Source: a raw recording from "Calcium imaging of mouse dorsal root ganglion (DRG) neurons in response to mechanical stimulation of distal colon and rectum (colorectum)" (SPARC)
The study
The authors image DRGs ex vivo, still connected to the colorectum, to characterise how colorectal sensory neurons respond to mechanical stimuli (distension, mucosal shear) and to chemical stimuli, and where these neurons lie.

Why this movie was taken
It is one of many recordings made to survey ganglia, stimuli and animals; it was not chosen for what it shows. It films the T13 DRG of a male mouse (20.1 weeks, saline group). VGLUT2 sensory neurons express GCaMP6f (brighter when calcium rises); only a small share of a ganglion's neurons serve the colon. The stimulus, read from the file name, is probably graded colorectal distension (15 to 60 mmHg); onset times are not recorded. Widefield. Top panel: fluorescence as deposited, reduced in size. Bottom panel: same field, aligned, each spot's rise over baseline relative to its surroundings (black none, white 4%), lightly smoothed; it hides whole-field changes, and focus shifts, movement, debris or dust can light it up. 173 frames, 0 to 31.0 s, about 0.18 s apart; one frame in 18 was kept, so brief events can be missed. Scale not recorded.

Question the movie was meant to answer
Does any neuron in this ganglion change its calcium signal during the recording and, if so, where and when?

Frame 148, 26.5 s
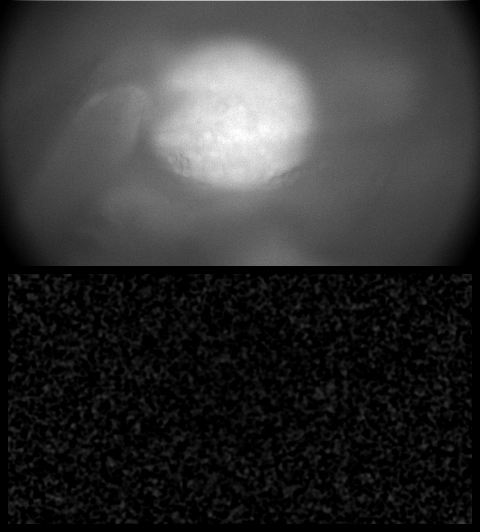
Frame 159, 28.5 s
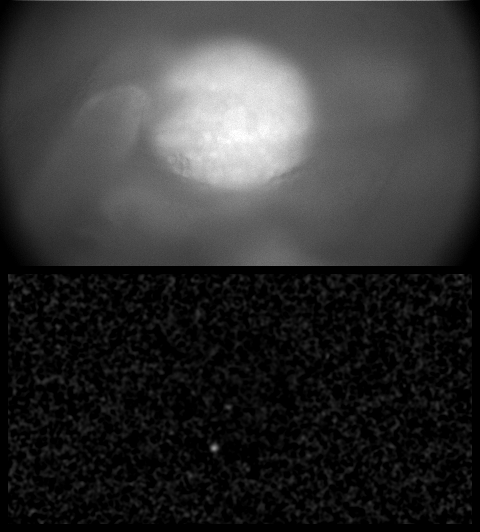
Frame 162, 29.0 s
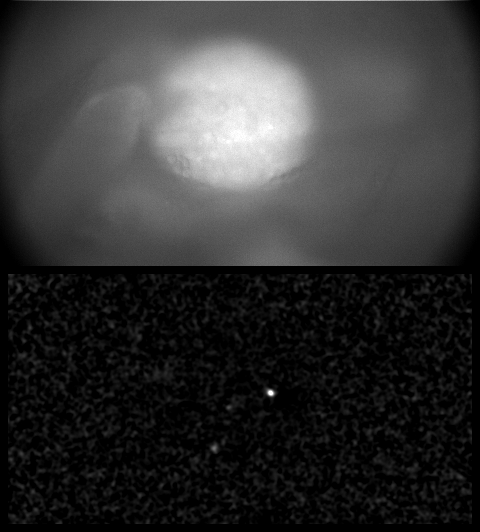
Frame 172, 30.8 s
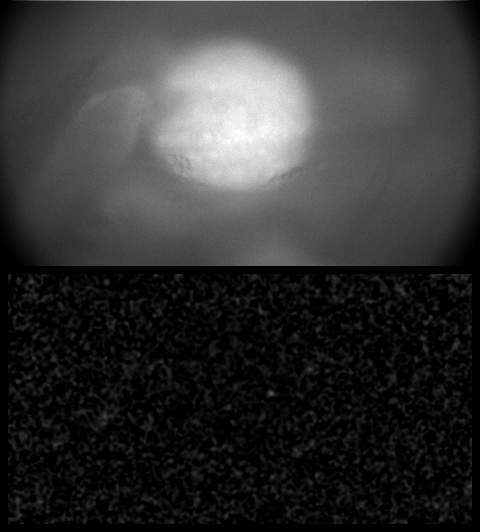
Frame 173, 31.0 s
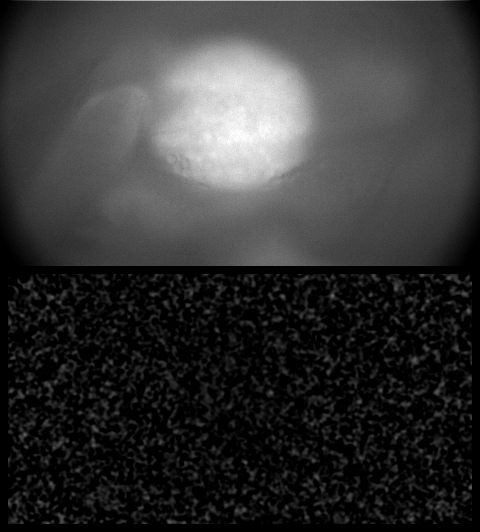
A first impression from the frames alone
One soma steps up about 5%, holds a flat plateau for about 0.9 s, then stops and clears calcium in place. Seen: the spot is absent at 28.5 s, very bright at 29.0 and 29.2 s, smaller at 30.1 s, weak at 30.8 s and barely left at 31.0 s, always in the same place. The raw measurements in the notes give a rise within about 0.2 s, a hold near 5 to 5.5% until about 29.7 s, then halving in about 0.6 s. Known: a single somatic spike gives a GCaMP6f transient that starts to fade at once. Inferred: a regular train lasting about a second, with entry matching clearance, that ends abruptly. This could be a phasic (rapidly adapting) mechanosensor, a short stimulus or a spontaneous burst. The cell shows no clear event in the preceding 28 s.

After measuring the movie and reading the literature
Brief nerve-cell response with a clipped top
One sensory nerve cell lights up for about two seconds near the end of the recording, probably because it fired a few impulses over half a second to a second, but the image ran out of brightness range at the top, so neither the true height nor a steady firing rate can be read from it.

Two tests this finding needs cannot be run: the traces at full frame rate without clipping, and alignment to the pressure log. What follows rests on one event in one cell.

A soma-sized spot in the right half of the T13 ganglion brightens near the end of this distension recording, and the event is real. Its local signal is flat for 28 s (SD about 0.3%), climbs within one frame at about 28.8 s to 4.7%, and falls to about 1% by the last frame. It stays in place, its surround does not change, and registration makes no difference; a gradual half-pixel drift cannot make a one-frame, few-pixel jump. A neuronal calcium transient is the natural reading.

The plateau cannot be read directly. The spot sits at grey level 236 of 255, and at its height 56-89% of core pixels are at 254 or 255; the enhanced panel is separately pinned at its ceiling for the same seven frames. Injected transients without any plateau also come out nearly flat once clipped. Thus the '5%' underestimates a peak-pixel rise of about 15%, and the flat top alone proves nothing.

Correcting for clipping nevertheless keeps the response prolonged. Treating clipped pixels as lower bounds, a hold of about 1 s followed by a 0.7-0.8 s decay beats a single slow event at four of four thresholds and an instant-rise event by far. The test recognised 15 of 15 injected holds and mistook none of 15 injected slow events for one. Against this, a slow single event is still acceptable in absolute terms, the unclipped fringe of the enhanced panel is rounded, and 13 never-clipped pixels cannot decide.

The best reading is a few action potentials over roughly half a second to a second. Three events within half a second fit as well as a continuous hold, so a regular train with calcium entry matching clearance is possible but unmeasured. Keeping one frame in 18 hides spike structure, clipping flattens the peak, and smoothing rounds the enhanced panel; none of these could create the spot.

The source paper treats such signals as routine: a response is a 3% rise within 200 ms, a single-spike transient lasts 1.31 s, and distension spikes usually run together. The group's earlier paper reports summation above 0.5 Hz, and rapidly adapting splanchnic afferents are known. Nothing biologically new remains.

The same place shows no comparable event in the four other movies of this ganglion, three of them at other depths. Two other cells rise from about 27.5 s during a slow tissue shift, hinting at a stimulus without establishing it. Whether clipping arose in the camera or in preparing this movie could not be determined.

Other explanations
1) Regular train at constant rate for about 1 s, stopping abruptly, entry balancing clearance (first reader): a special case of the above, about 25%. For: hold of about 1 s preferred. Against: a few unequally spaced events fit equally; rate constancy is hidden by clipping.
2) One spike with an unusually slow transient: about 20%. For: chi2 acceptable; one published GCaMP6f single-spike duration is 1.31 s. Against: loses to the hold at 4 of 4 thresholds; instant-rise form clearly fails.
3) Motion, focus, debris or dust: under 3%. For: y drift of about 0.4-0.5 px over the last seconds. Against: one-frame onset, fixed compact spot, flat surround, unchanged by registration.
On cause, separately: a pressure step, phasic or sustained, is untested. For: cells B (182,214) and weak C (141,228) also rise from about 27.5 s as the tissue drifts. Against: B has smaller transients at about 10.7 and 24 s. Spontaneous firing is equally open.

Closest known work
Nearest: PMC7991386 (opened): same laboratory, preparation and indicator; reports transients of this onset speed and says distension spikes blur together; does not discuss plateau shape or clipping in the parts read. Nothing of biological substance is left as new.
PMC6513768 (opened, part): lumbosacral version; paired sharp-electrode recordings show single spikes usually >3%, return to baseline in 1-2 s, summation above 0.5 Hz, resolvable to 4 Hz, few spikes at threshold; differs in ganglia.
PMC5898788 (opened, passages): GCaMP6s in DRG in vivo, about 200 ms rise and 700 ms decay per spike; differs in indicator and target.
PMC6288476 (opened, passages): review; mesenteric splanchnic afferents often rapidly adapting to distension; electrophysiology, no calcium traces.
PMC11017743 (abstract only): spontaneous DRG calcium activity in inflammatory pain.

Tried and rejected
First version of this report called the hold a clipping artefact: withdrawn. Its control (injected single exponentials of 25% or 40%, tau 0.95 s, giving near-flat clipped traces) shows only that the raw flat top is not evidence; after correction those injections decay at once (24, 17.5, 17, 14%), unlike the observed event, and models with equal error floors favour a hold.
Movement or focus: rejected. Repeated frames: rejected. Never-clipped pixels: uninformative tie, mask partly chosen on the event. Uncorrected r=3 trace favours a plateau (AICc -57.3 against -46.1) but is clipped. Earlier fits used unfloored errors, giving chi2 80-85 for hold-then-decay over 73 points, so neither model met the noise there. The 25% widths come from the smoothed clipped panel and overestimate. Clipped against unclipped cells: a clipped cell in lyr2_1 (78,232) is flat at 11%, three unclipped events (two cells in this movie, one in lyr1_1) are peaked; durations differ, so this is suggestive only. Dating the stimulus from movement: no sharp step.

